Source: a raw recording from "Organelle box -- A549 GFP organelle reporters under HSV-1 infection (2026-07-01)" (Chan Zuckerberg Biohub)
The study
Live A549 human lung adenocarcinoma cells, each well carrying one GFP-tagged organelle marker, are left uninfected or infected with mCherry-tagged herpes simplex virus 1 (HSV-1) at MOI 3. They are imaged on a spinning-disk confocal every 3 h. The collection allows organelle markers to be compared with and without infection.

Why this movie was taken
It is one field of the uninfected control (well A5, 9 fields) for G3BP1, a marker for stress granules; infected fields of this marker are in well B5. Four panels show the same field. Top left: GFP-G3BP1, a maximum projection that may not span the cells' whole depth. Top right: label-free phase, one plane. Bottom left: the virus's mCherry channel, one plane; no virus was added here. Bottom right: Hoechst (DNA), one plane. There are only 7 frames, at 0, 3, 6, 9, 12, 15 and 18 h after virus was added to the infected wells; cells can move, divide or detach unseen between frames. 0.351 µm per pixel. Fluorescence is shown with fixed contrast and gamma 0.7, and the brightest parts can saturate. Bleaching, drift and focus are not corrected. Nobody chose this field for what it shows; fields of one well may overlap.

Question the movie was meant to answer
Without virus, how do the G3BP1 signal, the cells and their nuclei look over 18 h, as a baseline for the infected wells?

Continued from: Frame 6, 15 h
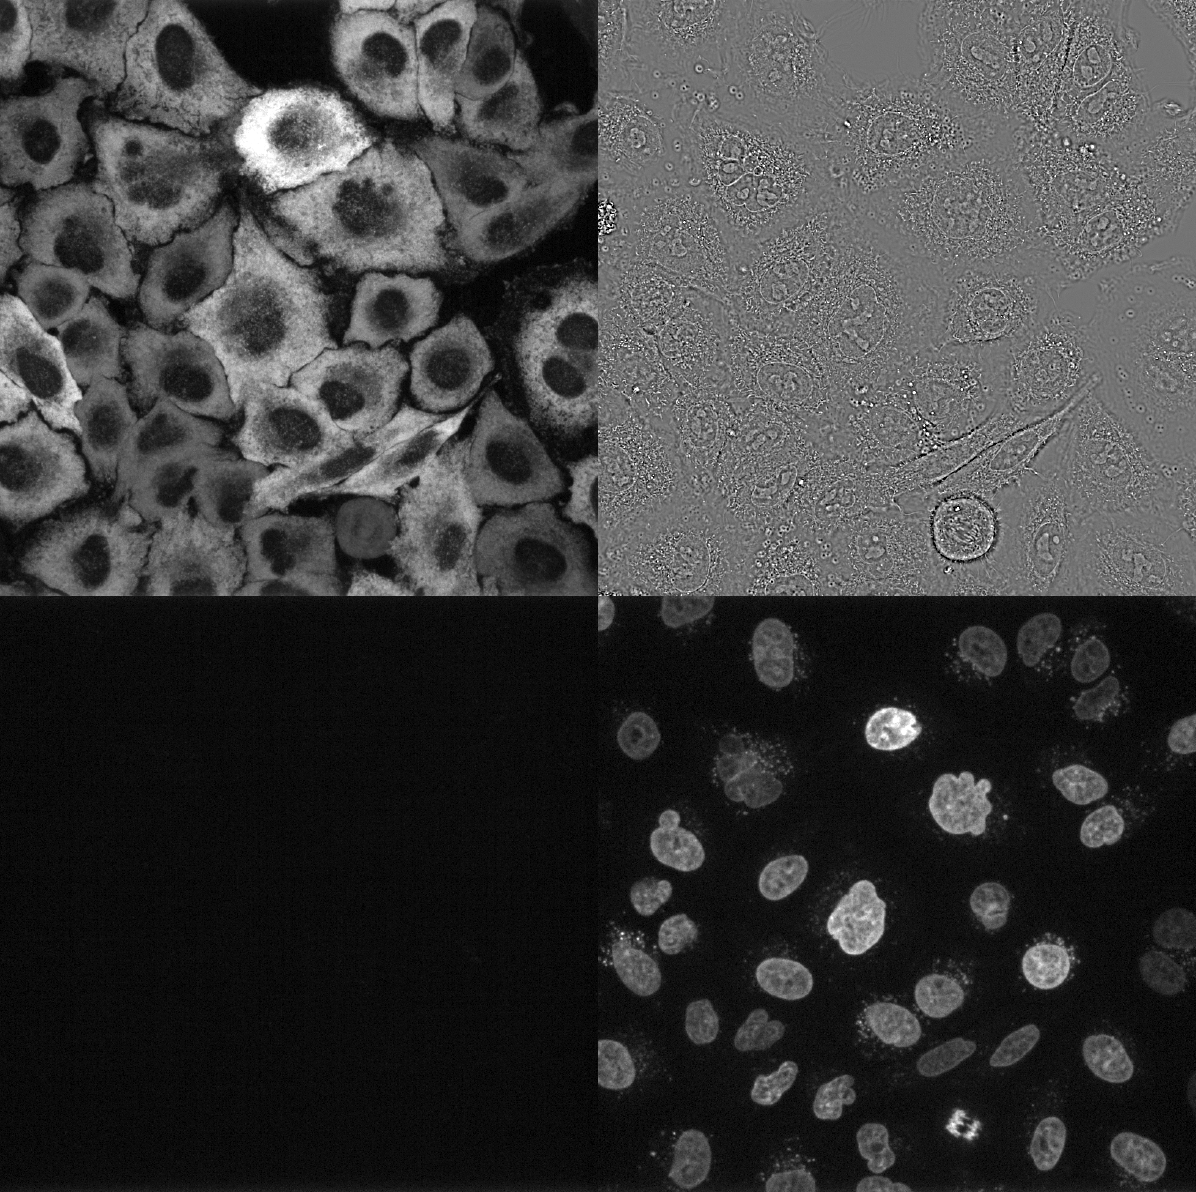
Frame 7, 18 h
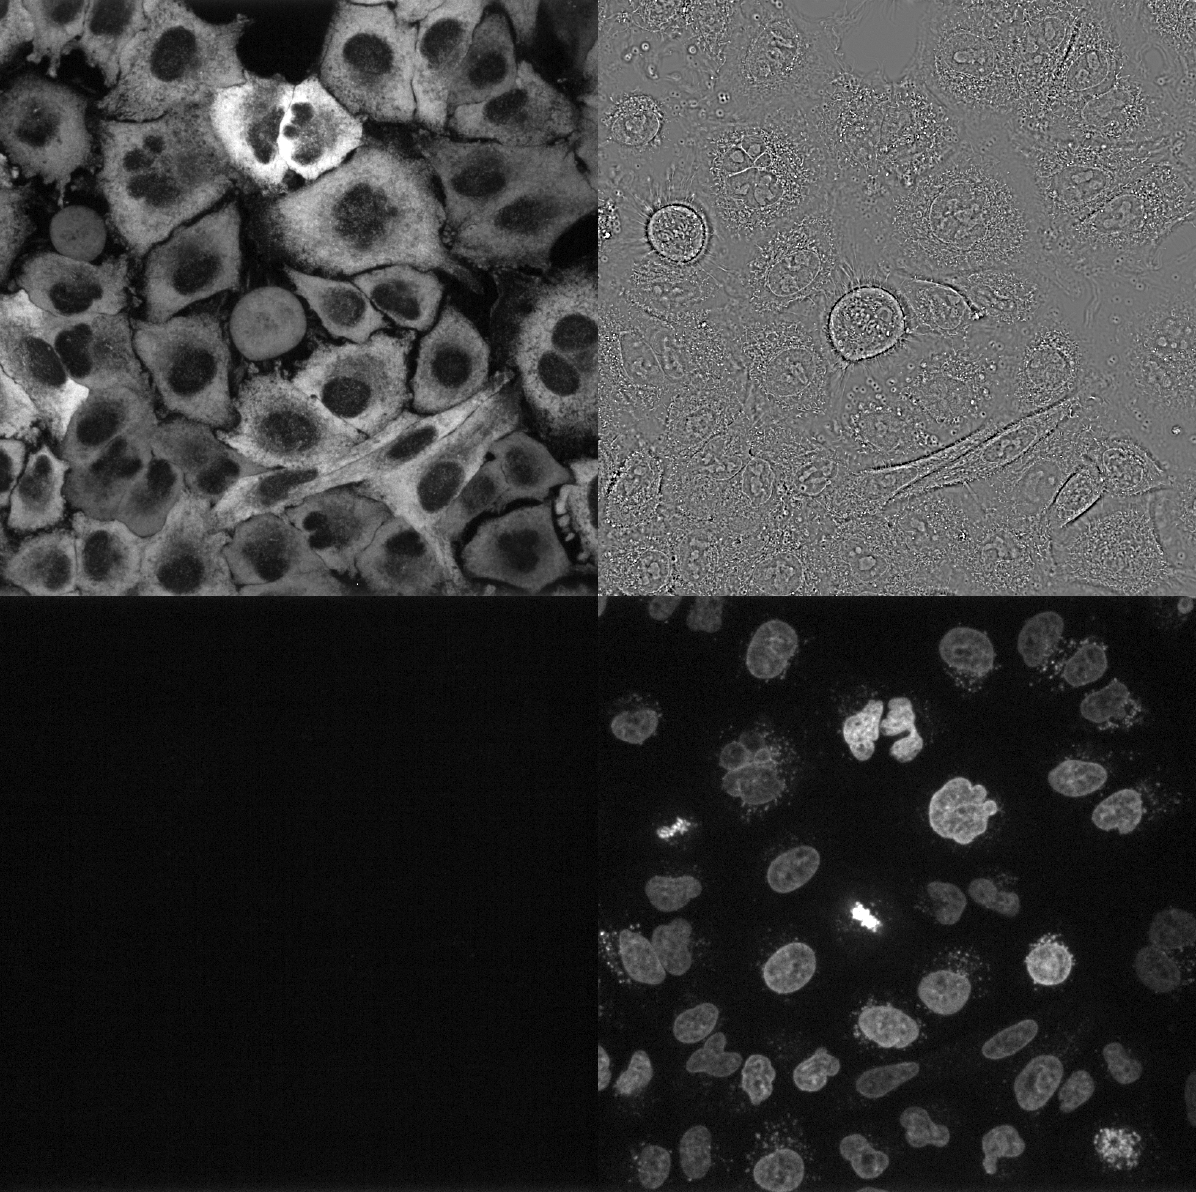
The uninfected population is still dividing, without forming stress granules. Two spread cells, including the large central one, have rounded up with their chromosomes packed into compact plates, most likely metaphase seen edge-on. Thin fibres radiating from them in phase are probably retraction fibres that keep a rounded cell tethered to its old footprint. G3BP1 spreads smoothly through both, only slightly reduced over the chromosomes, as expected after envelope breakdown. A cell near the lower right has coarsely condensed DNA but still excludes G3BP1 from its nucleus, fitting prophase.

The brightest cell has become two bright neighbours with lobed nuclei, and two other cells, one right of centre and one beside the prophase cell, have each become a pair of smaller cells; all three divisions passed unseen. The cell rounded at 15 h has probably finished too, since spread cells with small, notched nuclei now occupy its area. The cell at the right edge keeps its two nuclei in one cytoplasm, so its failed division has not been reversed.

The baseline for infected wells is therefore diffuse G3BP1, increasing crowding, frequent mitotic rounding and irregular but viable nuclei. Rounding or nuclear distortion alone would not indicate infection.

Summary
G3BP1 is an RNA-binding protein that stays soluble while translation runs and, as known from other work, condenses with untranslated mRNA when initiation stalls. In these uninfected A549 cells it stays diffuse in the cytoplasm and low over nuclei from 0 to 18 h (nuclear signal roughly a quarter of cytoplasmic). Isolated bright spots, clearest at 0–3 h and later only tiny in the brightest cell, never multiply, so no broad stress-granule response appears.

The population meanwhile migrates and proliferates. Cells cover about half the field at 0 h and about 85% at 18 h, and visible nuclei rise from roughly 30 to nearly 50, through division and probably some immigration. One cell is splitting at 9 h, with chromatin lagging between its chromosome masses, and its daughters have respread by 12 h. A second pair at the field edge shows a cleft at 9 h that is gone by 12 h, probably a failed cytokinesis that leaves a binucleate cell. An edge cell at 12 h is most likely in mitosis, and another cell is rounded in mitosis at 15 h. At 18 h two cells hold metaphase-like plates and a third looks prophase. When the envelope breaks down, G3BP1 spreads through the rounded cell without forming granules. Several further divisions are inferred from cells replaced by pairs of similar G3BP1 level. Many nuclei are lobed, yet their cells stay spread.

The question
For this field, the movie gives a clear descriptive baseline. G3BP1 is diffuse in all seven frames; cells spread and crowd together, rounding for mitosis; nuclei are oval, lobed or multiple, and condense only in cells that appear to be dividing. The virus channel stays dark. Rounding, condensed DNA or lobed nuclei alone therefore cannot mark infection. Two other control fields of this well look alike.

The absence of granules is informative, because this reporter can condense: in an infected B5 field many discrete G3BP1 granules appear in some cells by 6–9 h, at several times the spot density seen here. Two infected fields also show cells shrinking instead of closing gaps, and Hoechst drawn into nuclear rims, which the control nuclei lack. Granules can still form and dissolve within 3 h, and small ones may escape the projection. Fields of one well are not independent, so infection effects need counts over all fields and more wells.

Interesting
1. Lobed and multiple nuclei may be remade at faulty mitotic exits. The cell with lagging chromatin at 9 h leaves one daughter with a lobed nucleus at 12 h. The brightest cell's nucleus is roughly oval up to 15 h, but its two apparent daughters are deeply lobed at 18 h. In another control field a large binucleate cell rounds at 12 h, lies as three separate cell bodies at 15 h and is one multinucleate cell at 18 h, so furrows can regress. Chromatin bridges are known to cause furrow regression (PMC8699595), although none was seen in the binucleate cell here. Hoechst or light damage could contribute, but lobing predates imaging. Moderate confidence. Test: minute-scale imaging of histone, lamin and membrane tags, with low-light, dye-free controls.

2. Specks of Hoechst signal cluster beside many nuclei throughout. They are probably dye in lysosomes; mitochondrial DNA or mycoplasma are alternatives. The specks are certain, their identity is not. Test: LysoTracker and TFAM co-staining, mycoplasma PCR.

3. A cell at upper left keeps several nuclear compartments from 0 to 18 h without visibly dividing, while neighbours divide. It may be a polyploid, arrested cell, or simply slow cycling; the failed divisions above suggest how such a cell could arise. Persistence is fairly sure, arrest is speculative. Test: longer tracking with FUCCI, EdU and DNA-content measurement.

